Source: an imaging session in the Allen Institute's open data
# A motor cortex neuron switches on when the spout stops half a millimetre closer

A thirsty mouse used one neuron in its motor cortex to pull a water spout towards its mouth. Usually the spout stopped after eleven small steps. On a quarter of rewarded trials it took one or two more before the lick that released water. The reward was the same and the mouse began licking at the same rate, yet another neuron in the same field responded seven times more strongly, and a third lost most of its early response.

The neuron that controlled the spout fired as readily just after the mouse finished drinking, when firing earned nothing, as it did after the tone that opened a trial. Both observations suggest that this patch of cortex follows the details of what the animal does or feels, and that the brain-computer interface may borrow activity which already has other uses.

## The circuit and the experiment

The recording comes from primary motor cortex of a head-fixed, six-month-old female mouse, 125 µm below the surface, at the top of layer 2/3. Excitatory neurons here combine input from sensory cortex, thalamus and one another, and pass it to the deeper cells that command movement. They carried the calcium indicator GCaMP6s, which brightens when a cell fires and fades over a second or more. Twenty-two cells chosen by the experimenter were imaged about 19 times a second. Activity is given as the percentage rise in fluorescence above each cell's baseline.

One cell, the conditioned neuron, drove the spout. Each trial began with the spout withdrawing and a tone sounding. While the cell's fluorescence was above a threshold, the spout advanced in steps of about 0.55 mm. Eleven steps within ten seconds made a hit, and the next lick released water. A new trial could begin only when the cell was quiet again.

The mouse did a short block of 10 trials, with 7 hits, then a main block of 106 trials in 25 minutes, with 51 hits. In the main block a blue light came on after each trial, typically for 2.5 seconds, starting about two seconds into the drink on hits. The cells were also recorded at rest for about five minutes just before the task and again 16 minutes after it. Numbers refer to the main block unless stated otherwise.

In other work, mice in this task raise the conditioned neuron's activity within tens of trials, while most surrounding cells change little (Daie and colleagues, bioRxiv preprint, 2026). How much training this mouse had already received is not recorded.

## Different cells accompany drinking after one extra step

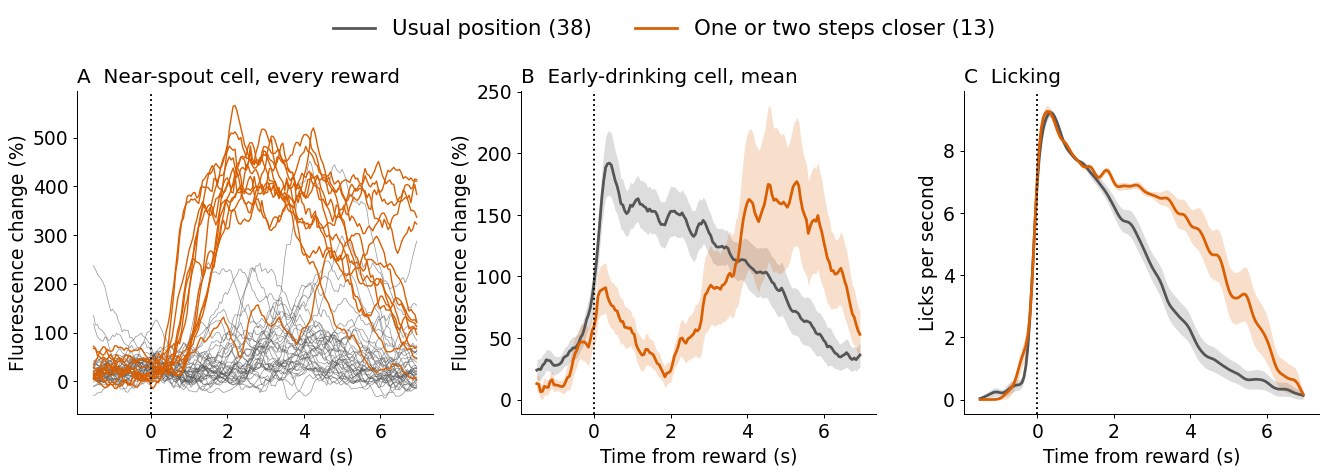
The spout could keep moving in the brief gap between coming within reach and being licked. On 13 of the 51 hits it did so. Judging by its steps, it ended about 0.55 mm closer than usual on eleven trials and about 1 mm closer on two.

One neuron, here called the near-spout cell, separated these trials almost perfectly (panel A). Two to three seconds after reward it averaged 397% with the spout closer and 56% with the spout in its usual place. Its average over that second exceeded 350% on 12 of the 13 close trials and was at most about 200% on the other 38, though a few of those brought a large response later. Its rise began about 0.6 seconds after reward and was half complete at 1.2 seconds. The short opening block gave an independent check. It contained one close trial, on which the cell reached 450%, against 53–160% on the other six hits. In ten minutes of rest the cell never rose beyond about 100%.

A second neuron, which normally fired from the first lick, did the opposite (panel B; shading in the figures is the standard error). One to two seconds after reward it averaged 153% with the usual spout and 34% with the closer one, and on close trials its main response came late in the drink. Four more cells were less active when the spout was close. Even without the near-spout cell and the conditioned neuron, the population distinguished the two positions on held-out trials, scoring 0.77 on a scale where 0.5 is chance and 1 is perfect. Without the early-drinking cell as well, it scored a marginal 0.68.

The number of licks cannot explain the early difference. The mouse made 16.5 licks in the first two seconds on close trials and 16.3 on the rest. But each contact lasted 54 rather than 45 milliseconds, and the bout continued for 5.3 rather than 3.3 seconds (panel C). The tongue need not have moved differently, since a nearer spout may be touched for longer and catch licks that would otherwise fall short.

Close trials were not assigned at random. They arose when the conditioned neuron was very active or the first lick was slow. Neither condition sufficed: on usual-position trials with a strongly active conditioned neuron, a slow first lick or a long bout, the near-spout cell averaged at most about 150% in the same second. The brain's position differed by less than a micrometre between the two kinds of trial.

These cells probably follow the posture of the tongue and jaw, or touch on the mouth or whiskers. Neurons in the tongue and jaw region of mouse motor cortex are known to encode lick direction (Mayrhofer and colleagues, Neuron, 2019), so sensitivity to distance is plausible. In the published version of this task the spout also carries a pole that the whiskers can feel. Two distinct ways of drinking could explain the nearly all-or-none response, although that is a guess. Averaged over all hits, the near-spout cell would have passed for a reward neuron.

## Activity passes from start cells to approach cells to drinking cells

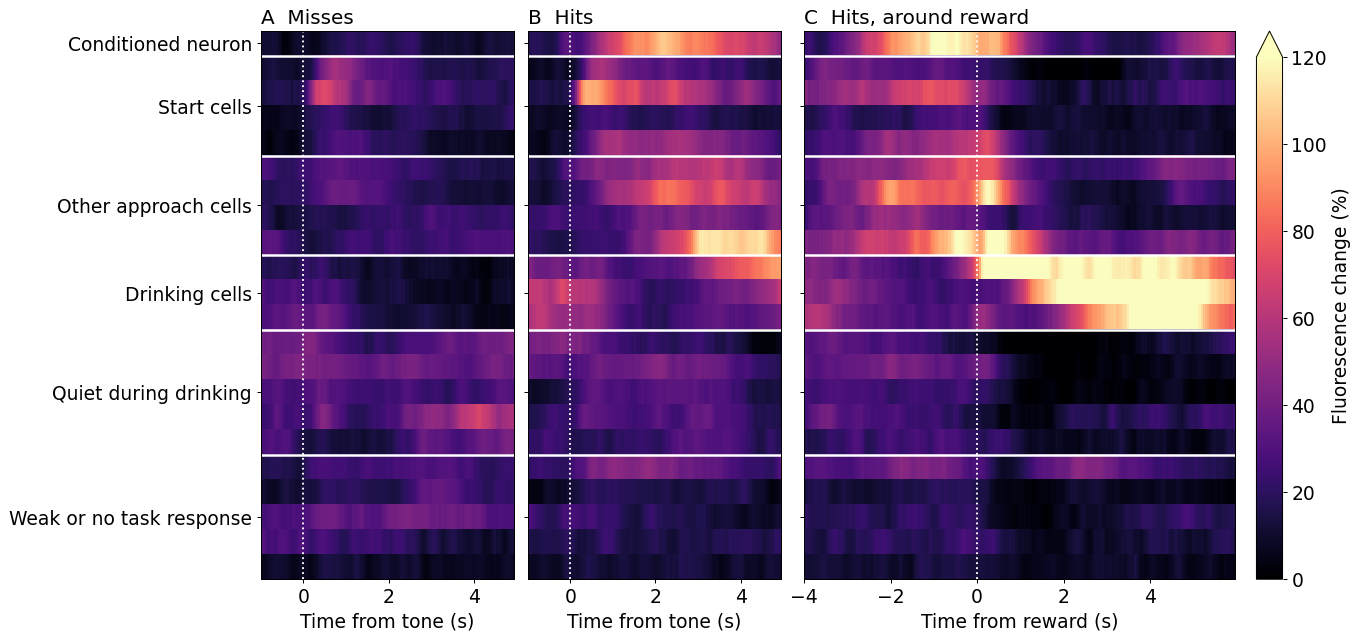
Each row of the figure is one neuron's average activity. Ten of the 22 cells brightened at the start of a trial, and four did so reliably even on misses. These four start cells reached half their peak 0.15–0.4 seconds after the tone. The spout withdrew just before the tone, so either event could be their trigger. Two responded almost equally whether the trial would succeed or fail, and two about half as strongly on misses. The conditioned neuron came later, reaching half its average peak at about 0.7 seconds.

In the last second before reward, ten cells were more active than during the late part of a miss. They included the conditioned neuron and all four start cells. Most of this approach activity fell away within two seconds of the first lick.

Three drinking cells then took over. On average the early-drinking cell reached half its peak at the moment of reward, the near-spout cell at 1.4 seconds, and a third at 2.5 seconds. This was not a fixed order: the early-drinking cell dominated first with the usual spout, and the near-spout cell with the closer one. The third was more active the longer the mouse licked (rank correlation 0.57).

Five other cells were active while the mouse waited and went quiet while it drank, falling on average from 40% late in a miss to 5%. Some of that fall may be dimming of the surrounding tissue, since three cells with no clear task response of their own also fell, from 21% to 9%. Those three were far from silent, with occasional unexplained events of 370–670%.

The sequence may reflect a succession of inputs as the mouse orients, prepares for the spout and drinks. Local inhibition could enforce the sharp exchange at the first lick, but no inhibitory cells were recorded.

## The conditioned neuron locked to the tone abruptly, then loosened

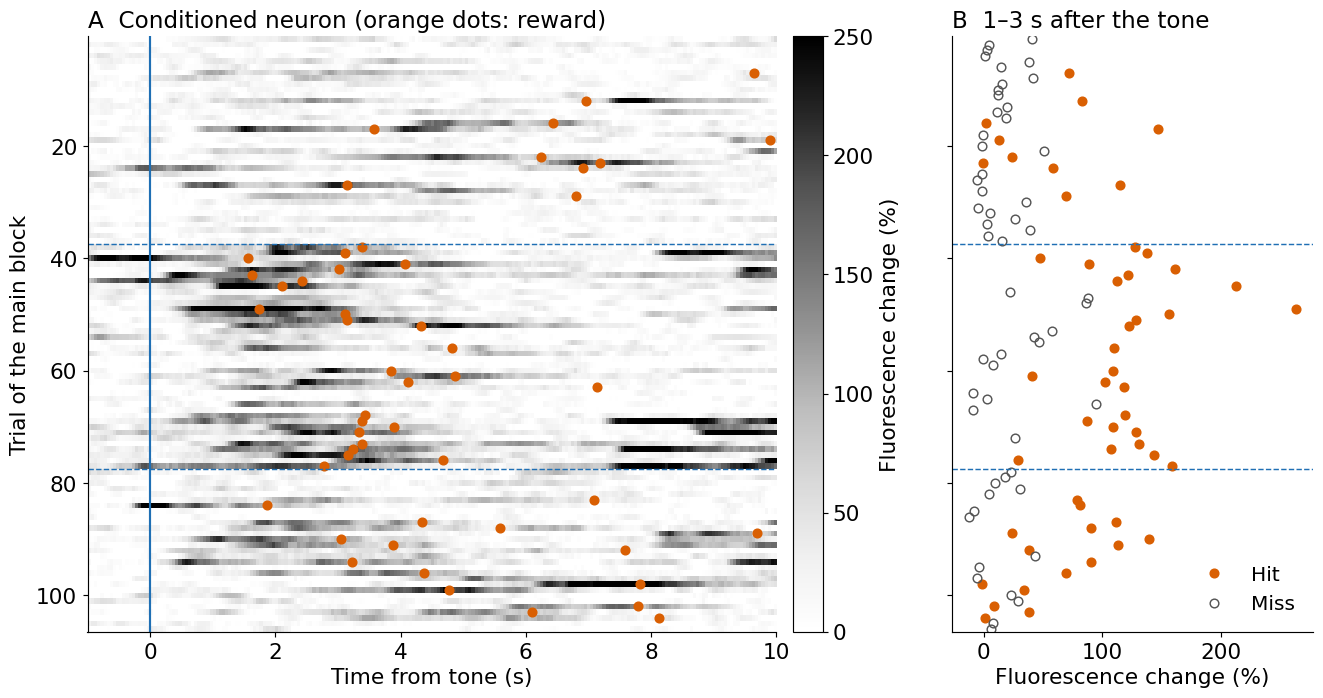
Performance did not climb steadily. The mouse hit on 10 of the first 37 trials, ending with eight misses in a row. It then made eight hits in a row, and 26 in the 40 trials from trial 38 onwards. It finished with 15 hits in 29 trials. The median time to bring the spout within reach was 6.6, 3.2 and 5.1 seconds in these three phases. Their boundaries, dashed in the figure, were chosen after seeing the results.

The conditioned neuron moved the spout mainly through bursts, meaning rises of at least 70 percentage points in half a second. What changed was how often they closely followed the tone. A burst came within three seconds of the tone on 5 of 37 early trials, 26 of 40 middle trials and 9 of 29 late trials. Bursts later in the trial stayed rare throughout, at two to four per minute.

From the first phase to the second, the cell's activity one to three seconds after the tone rose from 27% to 91%, before dropping back to 37%. The other 21 cells gained a median of 6 percentage points, and none gained more than 22. This agrees with the sparse changes reported by Daie and colleagues, though phases defined by success necessarily favour the cell that produces success.

An easier task does not explain the jump. The experimenter lowered the threshold several times and raised it once, but the cells also dimmed by about 20% over the block, and the threshold stayed at roughly 1.5–1.8 times the conditioned neuron's baseline. The adjustment at the jump was only 1.4%. The image shifted by about a micrometre at that time, which could mark a change of posture.

A change that appears in one trial and later fades looks like the mouse finding, and partly losing, an action or internal state that recruits this cell. Slowly accumulating synaptic change fits less well, although both could be at work. The successful opening block adds to the doubt that anything wholly new was learned at trial 38.

## The same neuron bursts again when drinking ends

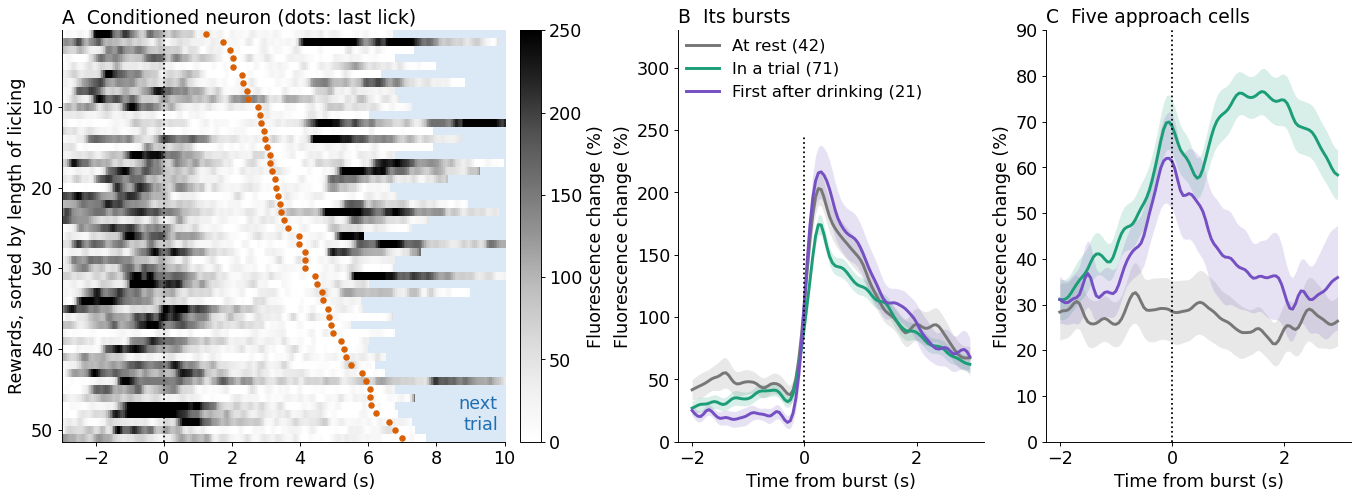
Once licking was under way, the conditioned neuron managed only about one burst per minute. Between the last lick and the next trial it produced 9.5 per minute. That matches the 8.5 per minute in the first three seconds of a trial, and far exceeds the 2.7 per minute in the pause after a miss. These second bursts followed 21 of the 51 rewards. They were at least as large as the bursts that moved the spout, averaging 183% against 140% over their first second (panel B).

They were timed to the end of drinking (panel A), arriving a median of 1.4 seconds after the last lick, with half falling between 1.2 and 1.8 seconds. Fifteen rewards were followed by a burst one to two seconds after the last lick, where five or six would be expected if the length of the bout were irrelevant. The blue light went off at about the same time, but it was not needed. In the opening block, with no blue light, a burst came within two seconds of the last lick after five of seven rewards.

These bursts could not move the spout. They delayed the next trial by a median of 2.2 seconds, because the cell had to fall quiet first. They also did little for the next attempt, which succeeded 14 times out of 21 after a second burst and 18 times out of 30 without one. Their rate was 12, 10 and 8 per minute across the three phases, so they were fully present before the cell locked to the tone.

The cell may belong to some action that follows a drink, such as resettling the paws or wiping the mouth. A rebound from inhibition is another possibility, though a gap of more than a second is long for that. If the action account is right, good performance may have consisted of making a similar action just after the tone.

## Its partners join it during the task but not at rest

Five cells were especially active alongside the conditioned neuron as the spout approached. Because they were picked for that, the bursts outside trials are the real test of their coupling to it (panel C above).

Within trials the five rose twice, first peaking as the conditioned neuron's burst began and again a second or two later. The first rise was 26 percentage points. It recurred, at 24 points, with the first burst after a drink, when the spout was still, although much of the field also brightened then, by about 10. Repeat bursts in the same pause brought no such rise. The later rise belonged to trials alone, at 39 points against 5 after drinking. Around bursts at rest the five showed no reliable change.

The five were consistently related to one another, with average correlations of 0.37 before, 0.33 during and 0.35 after the task, against about 0.05 among other cells. Their combined activity correlated with the conditioned neuron at 0.11 before, 0.31 during and 0.03 after. The conditioned neuron thus kept step with an existing group during the task, with no sign of a lasting bond.

It does not seem to drive these cells, since they began rising first and it can burst without them. The first rise could be shared input, perhaps tied to a movement made both in trials and after a drink. The second could be a response to the moving spout or preparation to lick, which would make the apparatus itself part of the link between these neurons.

## The last drink lingers without predicting the next outcome

After a hit, the next tone came a median of 3.8 seconds after the last lick, and on 11 of 51 occasions the mouse was still licking about a second before it. Just before the tone, the three drinking cells stood at 51–89% after a hit and 4–14% after a miss. Two of the cells that drinking silenced showed the reverse, at 1% and 18% after a hit against 38% and 56% after a miss. From this moment alone, the 21 cells other than the conditioned neuron revealed the previous outcome on 74% of held-out trials.

Much of this was the tail of drinking and its slowly fading calcium signal, and need not be a memory. After hits, the drinking cells averaged 165% when the mouse had licked within three seconds of the tone and only 21% otherwise, though the silenced cells recovered more slowly. The same pre-tone activity predicted the coming outcome on only 51% of trials, which is chance.

Success nevertheless came in runs. A hit followed 63% of hits and 35% of misses, more clustering than the three phases alone would give (p = 0.015). A slowly varying state, such as engagement or posture, may have carried over between trials, but these cells did not reveal it before the tone.

## Blue light produced no clear immediate response

The records call the blue light photostimulation but do not say what it was meant to act on. The mouse had received brain injections, whose contents are not listed. The light added a nearly equal amount of signal to every cell, bright or dim, amounting to about a third of a typical baseline. This appeared and vanished within about one frame, much too fast for the indicator. It was therefore an optical artefact, and the numbers above exclude it.

After misses, when no drinking confused matters, none of the 22 cells changed reliably as the light came on or went off. A small, instantaneous response would be hard to separate from the artefact, however.

A slower effect remains possible. Hits fell from 7 of 10 in the opening block to 1 of the first 10 with the light, and the conditioned neuron's bursts fell from 5.3 to 1.2 per minute. But the light was introduced only once, just after a pause and with that neuron about 10% dimmer against an unchanged threshold, and performance largely recovered with the light still in use. Distraction would explain the dip as well as any direct action on cortex.

## How far this reaches

These are 22 hand-picked cells in one mouse on one day, so the fractions are not a census of layer 2/3. Their signals include some light from surrounding tissue. Brain motion, sampled about once a second, accounted for a median of 5% of a cell's variance and at most 18%. Licking was the only movement available for analysis, which leaves the proposed roles of tongue posture, touch, paw movement and arousal untested.

The firmest results are the link between one cell and spout position and the timing of the conditioned neuron's second burst, both of which also appeared in the separate opening block. Deliberately varying the spout's final position while tracking the mouth, whiskers and paws would show which movements or sensations lie behind them.

